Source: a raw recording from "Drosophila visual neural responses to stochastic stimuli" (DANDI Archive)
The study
The authors image neurons of the motion-detection circuit in the optic lobe of living fruit flies viewing visual stimuli. They change ion channel expression in single cell types to ask how the timing of excitatory and inhibitory inputs affects the speed tuning of the direction-selective T4 and T5 cells.

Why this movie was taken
It is one of many recordings comparing Tm3 neurons (excitatory medulla inputs to T4) in control and channel-manipulated flies. This female is, going by its label (Tm3_GC6f_Mi1), a genetic control: Mi1 driver, no manipulation. Tm3 carries GCaMP6f, brighter as calcium rises; two-photon, 930 nm excitation. One greyscale panel, fixed contrast, scale not recorded. The clip is an excerpt (raw frames 9051-9830 of 11577), 195 frames over 59.69 s, each averaging 4 raw frames (about 0.31 s), so faster changes are blurred. Times assume 13 Hz; the series header says 3 Hz, taken to be an error. Frames are lightly smoothed and appear already motion-corrected, which can leave black margins and jumps; bleaching is uncorrected. The stimulus during this clip is not stored; stripes or uniform flicker are probably stray stimulus light. The view may be rotated or mirrored, and the clip may be uneventful.

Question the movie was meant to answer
How does calcium in control Tm3 neurons vary over time and across the field during a visual stimulation session?

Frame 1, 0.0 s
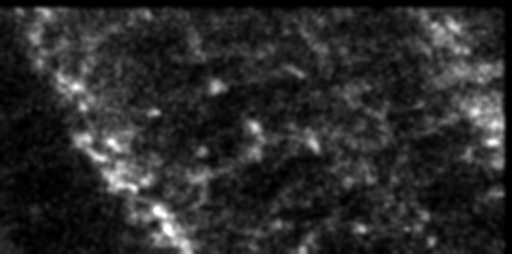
Tm3 neurons are transmedullary cells of the fly's visual system, repeated across its map of visual space, each pooling L1 input from several neighbouring columns (PMC4496578). From other work, L1 releases glutamate onto Tm3 in layers M1 and M5, more in the dark and less in the light, and Tm3 calcium rises to brightening (ON). That sign change is spread over several synapses: it needs glutamate-gated chloride channels in the circuit and also GABAergic inhibition, not only the L1-to-Tm3 contact (PMC6845231). Tm3 then releases acetylcholine onto T4 dendrites in layer M10. T4 compares this excitation with Mi1 input and with delayed or inhibitory inputs from other cells to compute direction, so the timing of Tm3's response matters for speed tuning. This control fly shows how Tm3 calcium behaves when channel expression is untouched.

GCaMP6f reveals Tm3 arbors in at least two places: a beaded band bordering unlabelled space and broader clustered patches at the opposite margin, where the field of view cuts them off. They look like synaptic swellings in separate layers. I call the far patches terminals for short, although Tm3's axon passes on through the medulla to end in lobula layer 4 (PMC4496578). Thin processes and isolated varicosities between them are probably axons and intermediate-layer branches crossing the plane. Darker gaps between the far patches fit a columnar arrangement, but I cannot assign layers with confidence.

At this moment the arbors are unevenly bright, with a few intense spots. One frame cannot separate high calcium from dense expression or good focus, so this serves only as a starting reference.

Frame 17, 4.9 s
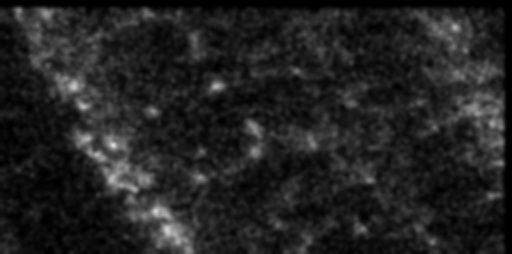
Calcium in Tm3 probably falls across the field over these five seconds, but not in every arbor at the same moment. The columnar patches at the far margin hold their signal until 3.4 s, then lose about a fifth of it by 4.0 s and about a third by 4.9 s compared with the start, keeping their outlines and the dark gaps between columns. The beaded band opposite declines earlier and more gradually, ending about a fifth dimmer. The isolated varicosity between the two regions drops within the first second and also ends about a fifth dimmer, and one of the paired middle-layer varicosities dims too.

A decline in many columns together would fit Tm3 losing excitatory drive as its inputs see less light, with calcium cleared by pumps and GCaMP6f unbinding over fractions of a second. A decline lasting a second or more would then reflect slowly falling drive. Bleaching would dim all parts smoothly, so the late, rapid drop in the far patches argues against it as the whole cause. However, fine processes sharpen and blur between frames, so slight movement in depth could contribute, and without the stimulus record I cannot call this an OFF response.

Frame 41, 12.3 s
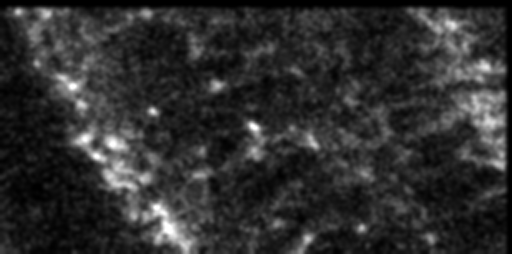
Tm3 calcium probably rises across many columns at once near the end of this interval. Through 11.1 s the terminals at the far margin stay mostly dim. The beaded band is climbing by 11.7 s, and by 12.3 s the band and the far terminals are each about a third brighter than at 11.1 s, while the columnar patches neighbouring those terminals gain about half. Some varicosities in between brighten as well. Unlabelled space outside the arbors stays dark, which argues against stray stimulus light. The recovery also shows that the earlier dimming was not simply irreversible bleaching.

Before that, single boutons in the far terminals flicker: the lower ones brighten sharply at 7.7 s and stay uneven through 9.8 s, while the patch as a whole fades again from 8.9 to 9.8 s. These flashes last one to a few frames and come with sharper outlines, so small movements are as likely a cause as local calcium entry.

A joint rise spread over about 1.2 s would fit a brightening over many columns: L1 releases less glutamate, the circuit relieves Tm3 of inhibition, and calcium enters its arbors. The processes also look sharper at 12.3 s, so refocusing may contribute, and this frame alone cannot show whether the rise lasts.

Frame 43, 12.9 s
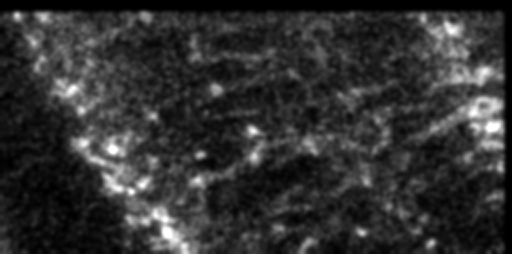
Tm3 calcium probably goes on rising on both sides of the medulla while the brain shifts and brings a distinctive slice of the arbors into the imaging plane. Over 0.6 s the far terminals and their neighbouring patches gain a further sixth in signal, and the beaded band stays at its new high level. In the same 0.6 s the diffuse terminal patch resolves into a ring around a dark core, with compact swellings beside it and a continuous process, probably an axon, running toward the middle layers. Fine neurites also emerge across the middle. Calcium can brighten an arbor already in view, but it would not readily redraw its outline this way, and the enlarged motion-correction margin also fits tissue movement, perhaps as the fly moved.

The movement does not explain the whole brightening. A fainter version of the same ring was in view at 9.8 s, before the rise; at 12.9 s, in what looks like the same slice, the far terminals are about 60% brighter and the beaded band about 40% brighter. A joint rise in calcium over many columns therefore remains the better reading, though I cannot tie it to light.

The ring may be Tm3 membrane and cytoplasm around an unlabelled profile or a large organelle; I cannot tell which.

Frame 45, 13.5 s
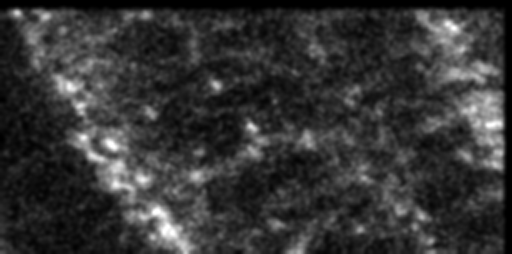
The brain probably settles back toward its earlier position, so the imaging plane leaves the slice of Tm3 arbor it had briefly entered. At the far margin the ring flattens by 13.2 s and merges into a broad, grainy patch by 13.5 s, while the axon leading from it breaks into faint segments and the fine neurites across the middle layers fade. The motion-correction margin also shrinks. Calcium clearance alone would dim these parts but leave their shapes, so the change in outline favours movement, probably a brief one such as a muscle twitch or pulsation of the brain.

The terminals still fluoresce strongly as a patch even as their detail is lost, and the beaded band and the larger varicosities remain in place. Tm3 calcium therefore shows no clear collapse. Raised calcium outlasting the movement would fit the joint rise suggested at 12.3 s, but a different mix of terminals in the plane could look the same.

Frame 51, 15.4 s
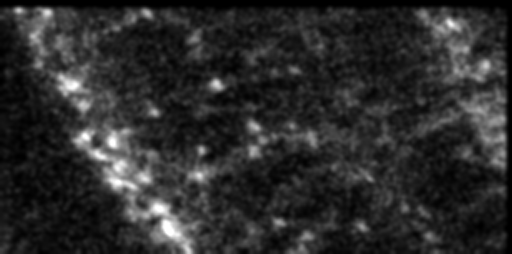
Calcium probably falls in the Tm3 terminals at the far margin while the beaded band stays high. The terminals keep intense spots through 14.8 s, then dim at 15.1 s and more clearly by 15.4 s, as does a pair of swellings farther along that margin. The axon leading from the terminals remains traceable and the beaded band is at least as bright as at 13.5 s, so neither bleaching nor a general loss of signal explains the decline.

Clearance as excitatory drive weakens would fit. The band could differ because its arbors belong to other columns, or because calcium is handled locally in each layer; these frames cannot separate the two. A tilt of the imaging plane could also dim one side alone.

Movement is still a concern: at 13.8 s the ring and axon sharpen again, then blur by 14.2 s. This corrects my view that the brain had settled after one brief shift; repeated motion, perhaps pulsation, is likelier.

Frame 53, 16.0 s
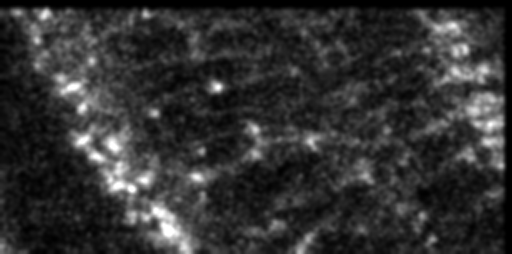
The Tm3 terminals at the far margin regain signal within 0.6 s, but movement of the brain probably accounts for much of it. They begin to recover at 15.7 s, and by 16.0 s the grainy patch has separated into compact, bright swellings with dark gaps, while a pair of small boutons stands out in the neighbouring group. Over the same interval a forked process linking varicosities in the middle layers sharpens, and another neurite comes into view nearby. This redrawing of outlines points to a new slice through the arbors.

Calcium may also rise: the terminals gain brightness while the axon leading from them does not, and the isolated varicosity and beaded band change little. Calcium entry confined to boutons could produce that difference, but so could a tilt of the imaging plane. The quick recovery together with refocusing weakens my reading of the dimming at 15.4 s as calcium clearance; defocus may explain much of it.

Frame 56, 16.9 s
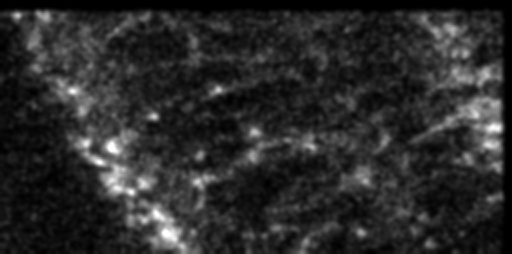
Calcium probably begins to fall in much of the Tm3 population as the brain moves again. From 16.0 to 16.9 s the beaded band and the columnar patches beside the far terminals each lose a little under a fifth of their signal, and the isolated varicosity loses about a third. At 16.3 s the varicosities and boutons blur on both sides of the medulla, but by 16.9 s many are as crisp as at 16.0 s and still dimmer, so defocus alone is a poor explanation. Clearance of calcium as the raised drive ends would fit.

The far terminals where the axon ends are the exception: they keep their bright spots and nearly all of the gain seen at 16.0 s. In the beaded band, one round bouton recovers fully while an adjacent one stays dimmer than at 16.0 s. Local calcium could differ between boutons, but unequal refocusing explains this just as well.

The new slice also shows how the arbors are joined. The isolated varicosity now sits on a thin neurite that continues toward the far margin, and the axon leading from the far terminals returns as a sharp, straight process. This supports the earlier guess that isolated varicosities are swellings along Tm3 processes crossing the plane.

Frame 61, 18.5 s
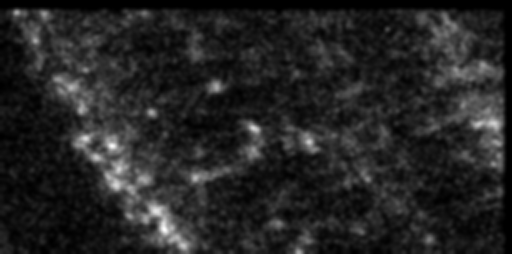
Tm3 calcium probably continues to fall on both sides of the medulla. Between 16.9 and 18.5 s the far terminals lose about a quarter of their signal, the neighbouring columnar patches about a fifth and the beaded band about a seventh, which leaves the band nearly 30% below its level at 16.0 s. The decline is therefore shared rather than confined to the far terminals. The forked middle-layer varicosities keep their signal, so bleaching is not the cause.

The brain also keeps moving. The terminals blur at 17.5 s, then at 17.8 s the ring around a dark core returns beside an intensely bright bouton, much as it looked at 12.9 s. The ring is therefore a stable part of the arbor that the imaging plane keeps revisiting, which supports back-and-forth motion such as pulsation, although this sampling is too coarse to establish a rhythm. Because the slice is so similar, the two moments can be compared: at 17.8 s the ring and the beaded band are each about a quarter dimmer than at 12.9 s, while the bouton is almost as bright. That fits calcium clearance as excitation weakens, with this bouton lagging.

The bouton's own loss of brightness from 17.8 to 18.2 s comes with blurring, so defocus can explain part of it.

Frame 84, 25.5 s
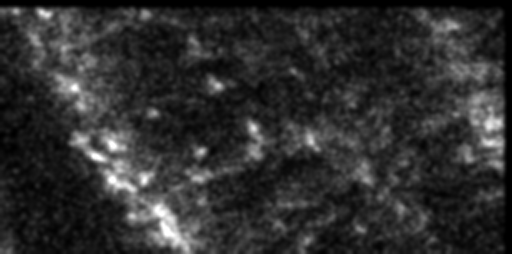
Calcium probably rises abruptly in the Tm3 arbors at the end of this interval, most clearly in the beaded band. The band holds roughly steady from 20.9 to 23.4 s, sinks to a low at 24.3 s, then gains more than a third of its signal in a single 0.3 s step between 25.2 and 25.5 s. The far terminals where the axon ends rise in the same step by about 40%, and the isolated varicosity and the forked middle-layer varicosities brighten too. The columnar patches next to those terminals gain little, so the rise is shared but uneven. The space outside the arbors gains very little, so stray light is unlikely.

Blurring accompanies the low at 24.3 s, so defocus contributes there. The comparison with 20.9 s is fairer: the same boutons are similarly sharp, yet the band is more than a quarter brighter at 25.5 s. The isolated varicosity is no brighter than at 20.9 s, another sign that arbors differ.

A rise this fast across both sides of the medulla would fit brightening over many columns relieving Tm3 of inhibition, but a small depth change could still contribute, and the stimulus is unknown. The far terminals flicker meanwhile, bright at 19.7 s and dim again by 20.9 s, so no lasting recovery precedes the step.

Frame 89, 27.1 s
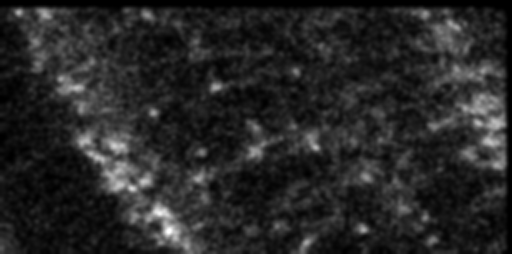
Calcium probably falls in the Tm3 arbors of the beaded band, so the rise at 25.5 s was short-lived there. The band's boutons lose brightness stepwise over about 1.6 s. At 26.2 s several are still crisp and one round bouton stays intense, but by 26.8-27.1 s that bouton is a dim, grainy patch and its neighbours have lost their peaks. GCaMP6f normally decays within fractions of a second, so a fall this slow would suggest gradually waning excitation rather than the indicator's own decay.

The far terminals do not follow: they hold their signal and look fuller by 27.1 s, with a short process leading into them. Bleaching therefore cannot explain the band's loss. Different columns or layers could be driven differently, but a tilting imaging plane would also favour one side. Movement clearly contributes in the middle layers, where one varicosity of the forked pair nearly disappears while its partner persists and new thin neurites emerge.

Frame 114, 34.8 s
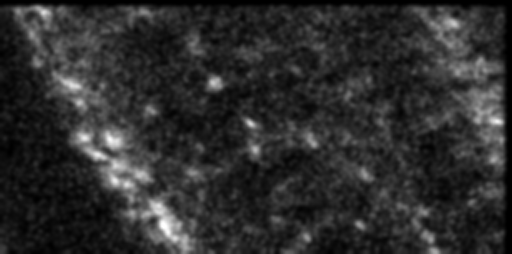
Calcium probably rises again across much of the Tm3 population at the end of this interval, after several seconds at a low level. The beaded band is weakest at 28.3 s, recovers by 30.8 s and slips back by 32.3 s. Between 34.2 and 34.8 s it gains nearly 30% along most of its length, most of it in one 0.3 s step. The isolated varicosity and the columnar patches beside the far terminals gain about a quarter or more over the same steps, and the far terminals where the axon ends gain about a tenth. The same boutons are recognisable throughout, and the dark space outside the arbors does not brighten with them, so more calcium in many columns is plausible. Renewed excitation as inhibition eases could do this, but without the stimulus record I cannot tie it to light.

The far terminals lose their compact bright spots by 30.8-32.3 s, earlier than the band, but both regions are low together at 32.3 s and then rise together, so they differ in size and timing rather than in direction. The smaller gain at the axon's end could reflect weaker drive to those columns or layers, or a less favourable slice. The forked varicosity that had nearly vanished at 27.1 s is back beside its partner by 29.5 s, so its loss was probably movement rather than a lasting change.

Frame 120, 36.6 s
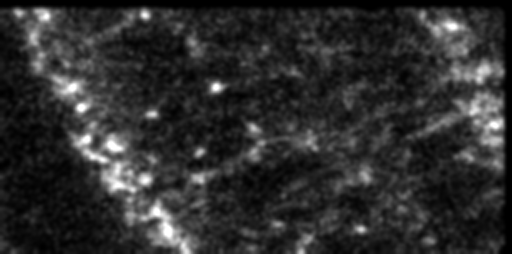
Tm3 calcium probably stays high in the beaded band and rises further in the far terminals, while the brain moves. The band, having risen at 34.8 s, gains a little more and holds steady throughout, whether the far outlines are sharp or blurred, as do the upper boutons beside the far terminals. The terminals themselves split into compact swellings at 35.1 s, turn grainy and lose about a fifth of their signal from 35.4 to 36.0 s, then jump by about 40% at 36.3 s and keep it at 36.6 s, with their bright spots and dark intercolumnar gap restored. The axon leading from them sharpens and blurs in step, so much of the dip and return is the imaging plane leaving this slice and coming back. Yet at the two sharp moments, 35.1 and 36.6 s, the terminals as a whole are nearly a fifth brighter at the later one and the band and the neighbouring columnar patch about a tenth brighter. Additional calcium entry on both sides would fit; a small difference in depth could still account for part of it.

By 36.6 s, a thin neurite joins the forked varicosities to swellings on either side, roughly in line with the far axon. This strengthens the view that these are boutons along Tm3 processes crossing the medulla, though the gap leaves it uncertain whether they belong to one cell.

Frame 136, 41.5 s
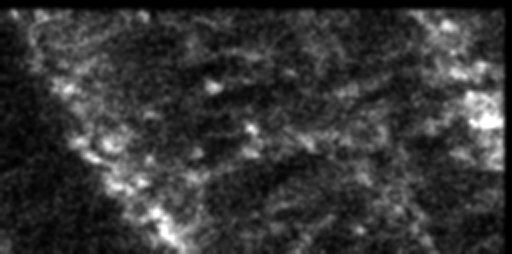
Calcium probably rises in the far Tm3 terminals at the very end, on top of a level that has stayed high across the field. These terminals go grainy and dim by 38.2 s, recover compact boutons at 39.1-40.3 s, soften by 40.6 s, then become intensely bright at 41.5 s. In that last 0.3 s they gain about 45%, the columnar patches beside them about a quarter, the fine neurites of the middle layers more than a third, and the beaded band about a tenth. A bouton near the patch's lower edge is already bright at 40.0 s and exceeds that level at 41.5 s. Calcium entry shared by many columns but strongest in these boutons would fit. But the axon breaks into fragments and new neurites appear in the middle layers, so a new slice through the arbor also contributes.

The beaded band sags by about a sixth between 36.6 and 41.2 s and partly recovers at the end. It remains about a third brighter than before its step at 34.5 s, so that rise has now lasted about seven seconds. From other work, Tm3 answers a single sustained light step only transiently (PMC6845231). A plateau this long would therefore suggest continuing or repeated excitation rather than one brightening, if it is calcium throughout.

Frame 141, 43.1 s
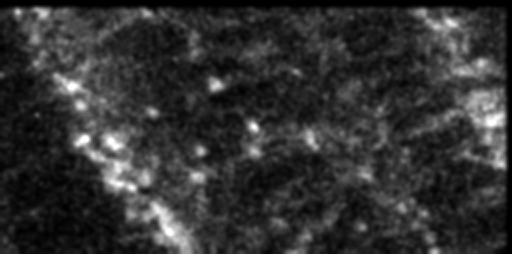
Calcium probably falls in the Tm3 terminals at the far margin after a brief peak. At 41.8 s the ring around a dark core returns sharply, with intense boutons beneath it and a continuous axon leading in, so part of the brightening at 41.5 s was probably the brain moving this slice into the plane. From 41.8 to 43.1 s the terminals lose about a fifth of their signal, and the columnar patches beside them nearly as much. The loss is steady from frame to frame even though the outlines blur at 42.2 s and a fainter ring reappears at 42.5 s with the axon still traceable, so it does not simply follow focus. By 43.1 s the lower bouton has shrunk and dimmed while remaining the patch's brightest point. Clearance of calcium as excitation wanes would fit this decline, but the ring never regains its earlier sharpness, so defocus could account for part of it.

The beaded band does not share the loss: it holds the high level it reached by 41.8 s, its boutons become more compact, and varicosities in the middle layers stay bright. That rules out bleaching as the main cause. The far side may simply be settling from an extra peak back to the raised level that both regions have shared since about 36.3 s.

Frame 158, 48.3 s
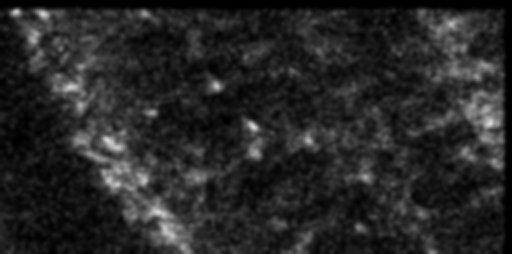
Calcium probably falls across much of the Tm3 population, ending a raised state that has lasted since about 34.5 s. The beaded band, the columnar patches beside the far terminals and the isolated varicosity are all very bright at 45.8 s, when the whole arbor is also crisp. The band then declines stepwise and by 48.3 s has lost about a third, returning to its level before the rise. The far terminals join late: between 47.4 and 48.3 s they lose about a third of their signal while the band and isolated varicosity lose about a fifth. Clearance as excitation weakens over many columns would fit. A depth shift could also dim both sides, since many boutons soften at 48.3 s, but the band's fall was under way before that. The forked varicosities keep much of their signal, so bleaching is unlikely.

The far terminals' lower bouton is bright until 45.2 s, weak at 46.2-46.5 s, and intense again from 46.8 s. The rest of the terminal patch dips and recovers with it while the axon stays visible, so this is a change in the whole patch rather than in one bouton; calcium or a tilt of the plane could produce it. The neurite linking the forked varicosities to swellings on either side returns at 44.0 and 46.5 s, supporting a continuous process there.

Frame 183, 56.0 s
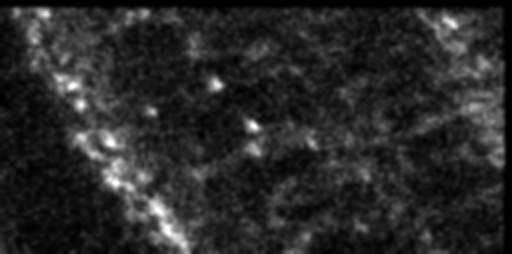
Calcium probably rises again in the Tm3 arbors of the beaded band at the end of this interval, after about seven seconds at a low level. The band never recovers the brightness it lost by 48.3 s: it gains only slightly by 49.5 s, drifts a little higher by 52.0-52.3 s, when both regions hold compact bright boutons, then sinks with the far terminals to a shared low at 55.4-55.7 s. The fall at 48.3 s was therefore the end of a long raised state, not a brief dip. Between 55.7 and 56.0 s the band gains about a quarter in one step, and several of its upper boutons exceed their level at 52.3 s, when detail was also crisp. The isolated varicosity and the upper forked varicosity brighten in the same step. Renewed excitation across columns would fit.

The terminals where the axon ends gain a little but stay dimmer than at 52.3 s, without bright boutons, although the neighbouring columnar patch gains one. Column- or layer-specific drive could explain this, as could a shift in the imaging plane.

The far axon now extends as a faint line nearly to the middle-layer swellings beside the forked varicosities. This narrows the gap noted at 36.6 s and strengthens the case for one Tm3 process, though overlapping neurites from different cells remain possible.

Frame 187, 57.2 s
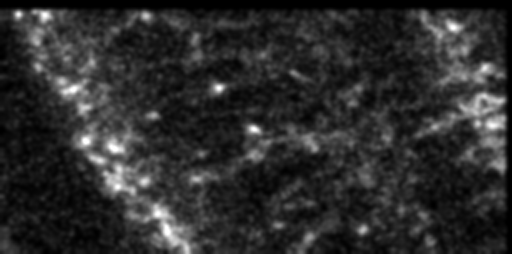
Tm3 calcium probably stays raised in the beaded band but not clearly in the far terminals, while the brain returns a familiar slice of those terminals to the imaging plane. The terminals partly sharpen at 56.3 s and become grainy and dim at 56.6-56.9 s. Within the next 0.3 s the ring around a dark core reappears, with a bright bouton beneath it and a crisp axon leading in, much as at 17.8 and 41.8 s. The recurrence of this arrangement favours revisiting the same depth over a new burst of calcium entry there.

The ring was also in view at 52.3 s, before the band's rise, which allows a fairer comparison. The terminals, the ring and the lower bouton are no brighter now than then, whereas the beaded band is about a fifth brighter and the neighbouring columnar patch's bouton about a quarter brighter. Movement along one depth axis does not easily raise one side while leaving the other unchanged in the same slice, so drive that differs between columns or layers becomes more plausible, though a tilt of the plane remains possible.

The band as a whole holds its level from 56.3 to 57.2 s, although some upper boutons dim even as detail returns. A thin neurite again links the forked varicosities to swellings on either side, but a gap remains before the sharply focused far axon, so their continuity is still unproven.

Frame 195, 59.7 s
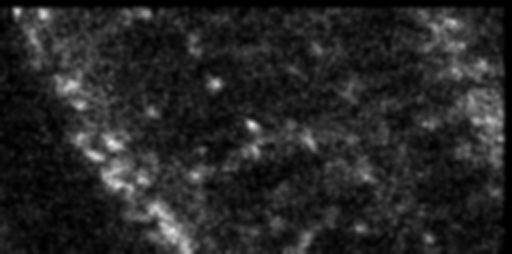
Tm3 calcium may fall modestly on both sides of the medulla, while the brain again moves in and out of one slice. The far terminals lose their ring by 57.5 s and stay grainy through 58.8 s. At 59.4 s a smaller, fainter ring returns with a crisp axon and bright lower boutons, and at 59.7 s it is lost again, leaving only a fragment of the axon. Ring and axon returning and vanishing together within about 0.3 s fits movement better than calcium.

The two sharp moments, 57.2 and 59.4 s, make the fairest comparison: the ring, the neighbouring patch's bouton and many band boutons are dimmer at the later one. Weaker excitation over several columns would fit, but the ring's changed shape shows that the depth is not identical. The neurite linking the forked varicosities is clear at 59.4 s, so bleaching is not the obvious cause. It still does not visibly reach the far axon, although both are sharp, so their continuity remains unproven.

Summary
Tm3 neurons carry brightening signals through the medulla. From other work, light lowers glutamate release from L1, and inhibition is lifted from Tm3 through glutamate-gated chloride channels and GABAergic steps spread over several synapses (PMC6845231). Calcium then enters, and acetylcholine excites T4 dendrites. GCaMP6f here shows Tm3 arbors in a beaded band, in clustered swellings at the far margin (called terminals here, although the axon ends in the lobula), and in varicosities and thin processes between them.

The arbors stayed in place while their brightness rose and fell in shared episodes. The field dimmed by 4.9 s. It brightened at about 12 s and faded after 16 s. The band jumped within 0.3 s at 25.5 s and fell back by 27.1 s. A raised state ran from about 34.5 to 47.5 s, with the far terminals joining fully at 36.3 s and peaking at 41.5-41.8 s. The band rose again at 56.0 s and was declining by 59.7 s. In the episodes near 12 and 35-47 s the band was about a third brighter than between them. Meanwhile the brain moved: a ring and axon in the far terminals repeatedly appeared and vanished (for example 9.8, 12.9, 17.8, 41.8, 52.3 and 57.2 s), often within a single 0.3 s frame.

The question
The movie answers this partly. Tm3 fluorescence varied in episodes lasting from about one to thirteen seconds, largely together across the field: the band's time course correlated at 0.67 with the far terminals and at 0.85 with the columnar patches beside them, and when both band and terminals changed clearly over 1.2 s they moved the same way about four times in five. Movement explains only part of this. Within an episode, whether the ring was visible changed the far terminals by about 8-14% and the band by only 1-2%. In matched views of the ring, the terminals were about 60% and the band about 40% brighter at 12.9 than at 9.8 s. Calcium is therefore the likelier source of the shared episodes, although slow depth changes cannot be excluded without a calcium-insensitive marker.

The regions did not respond equally. The far terminals held on while the band faded after 25.5 s, and at 57.2 s they were no brighter than in a matched view at 52.3 s although the band was about a fifth brighter. Two other control flies also showed rises shared across the field, recurring about every 10 s; this fly showed no such clean rhythm. Without the stimulus record I cannot identify ON responses or delays, and one control excerpt shows no effect of channel manipulation. The band ended no dimmer than it was in its early low state, so bleaching does not dominate, though slow bleaching is not excluded.

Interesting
1. The rises at 25.5 and 56.0 s were strongest in the band, with little or no lasting gain in parts of the far margin. Different columns or layers could be driven differently, or handle calcium differently. Confidence is low to moderate, because tilt of the imaging plane could mimic it. Volumetric imaging with a calcium-insensitive red marker, aligned to the stimulus, would test it.

2. The raised state from about 34.5 to 47.5 s outlasts the transient response that Tm3 gives to a single light step in other work (PMC6845231). Repeated or continuing contrast could sustain it, or the fly's behavioural state could raise excitability. Confidence is moderate that it is real calcium and low for either cause. Replaying the stimulus while tracking the fly's movement would separate them.

3. A ring around a dark core recurs in the far terminals. I am fairly confident it is a stable structure, but not what it is: Tm3 processes may wrap another neurite, or the core may be a large organelle. Co-labelling mitochondria and partner neurons, or electron microscopy of the same site, could distinguish these.

